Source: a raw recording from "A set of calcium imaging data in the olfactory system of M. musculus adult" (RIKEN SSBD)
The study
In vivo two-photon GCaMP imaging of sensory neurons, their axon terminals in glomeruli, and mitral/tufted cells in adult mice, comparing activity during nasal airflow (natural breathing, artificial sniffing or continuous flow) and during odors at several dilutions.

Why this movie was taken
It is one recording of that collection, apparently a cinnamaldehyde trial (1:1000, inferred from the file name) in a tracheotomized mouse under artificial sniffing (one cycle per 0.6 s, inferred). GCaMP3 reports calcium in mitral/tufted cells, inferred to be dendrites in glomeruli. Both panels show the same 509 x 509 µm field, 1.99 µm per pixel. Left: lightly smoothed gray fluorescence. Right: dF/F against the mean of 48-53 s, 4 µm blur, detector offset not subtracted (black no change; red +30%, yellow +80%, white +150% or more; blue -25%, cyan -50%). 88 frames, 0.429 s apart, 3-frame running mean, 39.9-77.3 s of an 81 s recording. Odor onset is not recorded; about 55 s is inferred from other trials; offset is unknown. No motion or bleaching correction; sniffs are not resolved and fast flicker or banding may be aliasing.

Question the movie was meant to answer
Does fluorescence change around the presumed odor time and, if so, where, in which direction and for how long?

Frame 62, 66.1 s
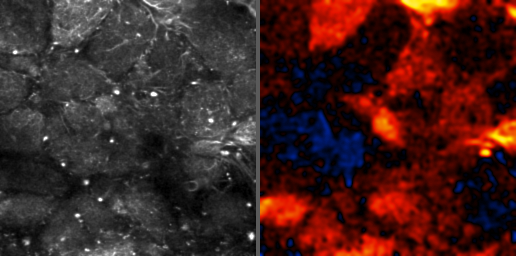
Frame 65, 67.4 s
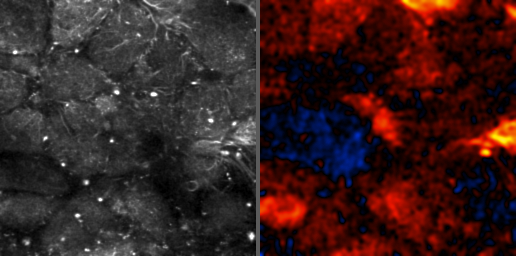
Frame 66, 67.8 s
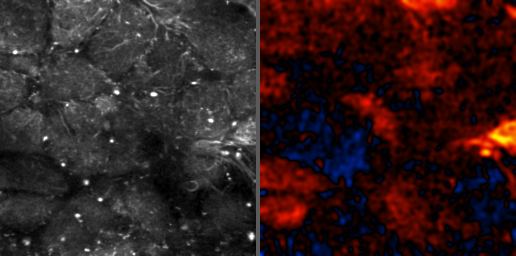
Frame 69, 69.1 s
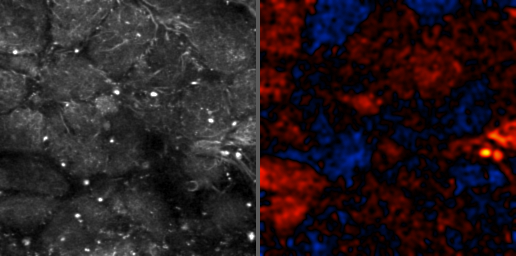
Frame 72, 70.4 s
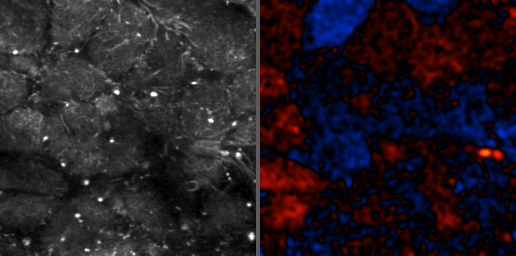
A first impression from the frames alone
A small compartment is recruited about 8-9 s after response onset and outlasts its neighbour. Seen: it climbs gradually from about 63.5 s to around 25%, stays up while the central tuft drops to reference, and fades near 70 s. The same outline brightens in the raw fluorescence. A single weak receptor input should begin with the odor and usually adapt, so so late a ramp is unusual. Inference: slow disinhibition as other tufts weaken, slow odor accumulation reaching a less sensitive receptor, or plateau firing within that tuft. A slow focal shift bringing the structure into plane is a rival.

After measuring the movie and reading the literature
One small glomerulus joins the odor response late
In three of three recordings of the same smell in the same spot, one tiny cluster of mouse olfactory-bulb dendrites brightens mainly 5 to 9 seconds after its neighbours and stays bright for about 1.5 to 2 seconds after they switch off.

Three things come first. No blank trial, other dilution or sensory-terminal recording was available, so the cause is untested. There is no z-stack. All three movies are the same field and odor, probably one mouse, so the claim covers one structure in 3 of 3 trials.

In this field of mitral/tufted dendrites, strongly driven glomeruli rise at about 55-56 s, decline by half between 58 and 63 s, and switch off near 68 s. One small oval, about 34 µm across and visible at rest, behaves differently. In the main movie it sits near +12% until about 63 s, climbs to about +45% at 66 s, is still at +33% at 68-69.5 s when the adjacent tuft is at reference, and falls by half at 70 s. The first reader was right, except that the peak is larger than 25% and a small step comes with the odor. Most of that step is also in the surrounding ring, but in the third trial up to 12% remains and may be its own.

The same pattern repeats in both other trials: late rise at 61.4 and 64.0 s, half-off at 69.6-70.0 s. Motion is too small to produce it. Texture in the silent glomerulus next door stays sharp. Against a purely neural reading, texture inside the compartment changes while it is bright, to a correlation of 0.57-0.79 with baseline; uneven activation of dendrites explains this, but a very local axial change is not formally excluded. Only a few positions in the dim left glomerulus show a larger late rise, in two of three movies, and two further small areas rise late more weakly. The running mean cannot create delays of this length.

The mechanism is inference. The tuft declines 2-3.5 s before the late rise in 3 of 3 trials, which suits release from inhibition. But trial order agrees in only 2 of 7 strong glomeruli, fast changes in tuft and compartment move weakly together, not opposite, and no early suppression is seen. Slowly facilitating weak input is the simpler account. Such rises, with slow decay after odor, are reported for glutamate input to mitral/tufted dendrites and for weakly driven glomeruli at higher concentration (PMC8059884); slow and on-off mitral/tufted glomeruli are reported too (PMC8474650). What is left as new is only the 5-9 s delay.

The source article could not be opened, so whether Figure S4 plots this glomerulus is unknown. I judge it a real, repeated example of a known class. A concentration series, a blank and sensory-terminal imaging would decide the cause.

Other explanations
1. Focal or axial shift: about 0.06. For: 0.2-0.5 px frame drift accompanies the odor, texture inside the compartment changes, no z-stack. Against: silent texture next door is unchanged in sharpness and correlation, local drift is at most 0.1 px, onset varies by trial while the fall follows odor-off, and structure and outline are sharp at baseline.

2. Scattered or out-of-focus light: about 0.05 for the late part, likely for most of the early step in main. Against the late part: the tuft falls while the compartment rises and is at reference while the compartment is lit. A deeper glomerulus beneath is not excluded.

3. Spontaneous event: below 0.01; 3 of 3 trials, pre-odor maximum 0.08-0.10.

4. Slow build-up of odor at a less sensitive receptor: about 0.15. Against: strong glomeruli decline to half by 58-63 s, though that can be adaptation. For: a sticky odor is plausible (inference). Not separable here.

5. Pure OFF response: excluded as the whole account in 3 of 3, as the rise begins 3.4-6.9 s before the tuft's half-off. An added offset component is possible in trial 3, where the peak is at 68.3 s.

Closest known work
NEAREST, OPENED: PMC8059884 (passages; eNeuro 2021, glutamate onto M/T dendrites): slow "facilitating" rises, prolonged increases returning slowly after odor offset, and recruitment of slowly increasing responses in weakly responsive glomeruli at higher concentration, with highly correlated M/T calcium. Same: kind of response and compartment. Differs: 2-4 s odors in the passages read. Left as new: only the 5-9 s delay within a response of about 12 s, in one small glomerulus.

PMC8474650 (opened, passages; eNeuro 2021): two-photon M/T output with 62/500 complex glomerular measurements, including on+off (28/500) and slow increase to the first pulse then suppression (18/500). Differs: repeated pulses, different odors.

PMC13066794 (opened, passages; iScience 2026): M/T glomerular OFF responses lasting seconds after 5 s odors; not late recruitment within the odor.

PMC6768483 (opened, passages): regional slow and fast sensory-input glomeruli; measures input.

PMC4672005 (opened, passages): adaptation delays M/T responses, by milliseconds.

PMC11908152 (not opened): heterogeneous M/T glomerular concentration responses.

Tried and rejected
Pre-odor correlation map to find a parent glomerulus: no consistent partner (left-central 0.16-0.18, above 0.03-0.45, tuft -0.19 to 0.01); weak test. Bright-spot focus test: spots near (116,91), (153,93) and (77,50) within about ±5%, but one at (112,140) fell by up to 10% in Cinnamaldehyde_1, and fitted widths and centres near (77,50) are contaminated by neighbours and saturation; replaced by unsaturated texture. My first disc null masked two late areas; rerun unmasked. Automatic segmentation in Cinnamaldehyde_1 merged with the left-central area, and outline overlap with main was only 0.18 there and 0.50 in _3. Processing: the 3-frame running mean (about 1.3 s) can smear edges by about one frame but cannot create a 5-9 s delay or a 2 s tail; the unsubtracted detector offset and gray gamma alter amplitudes, not order; the excerpt 39.9-77.3 s contains the whole response.

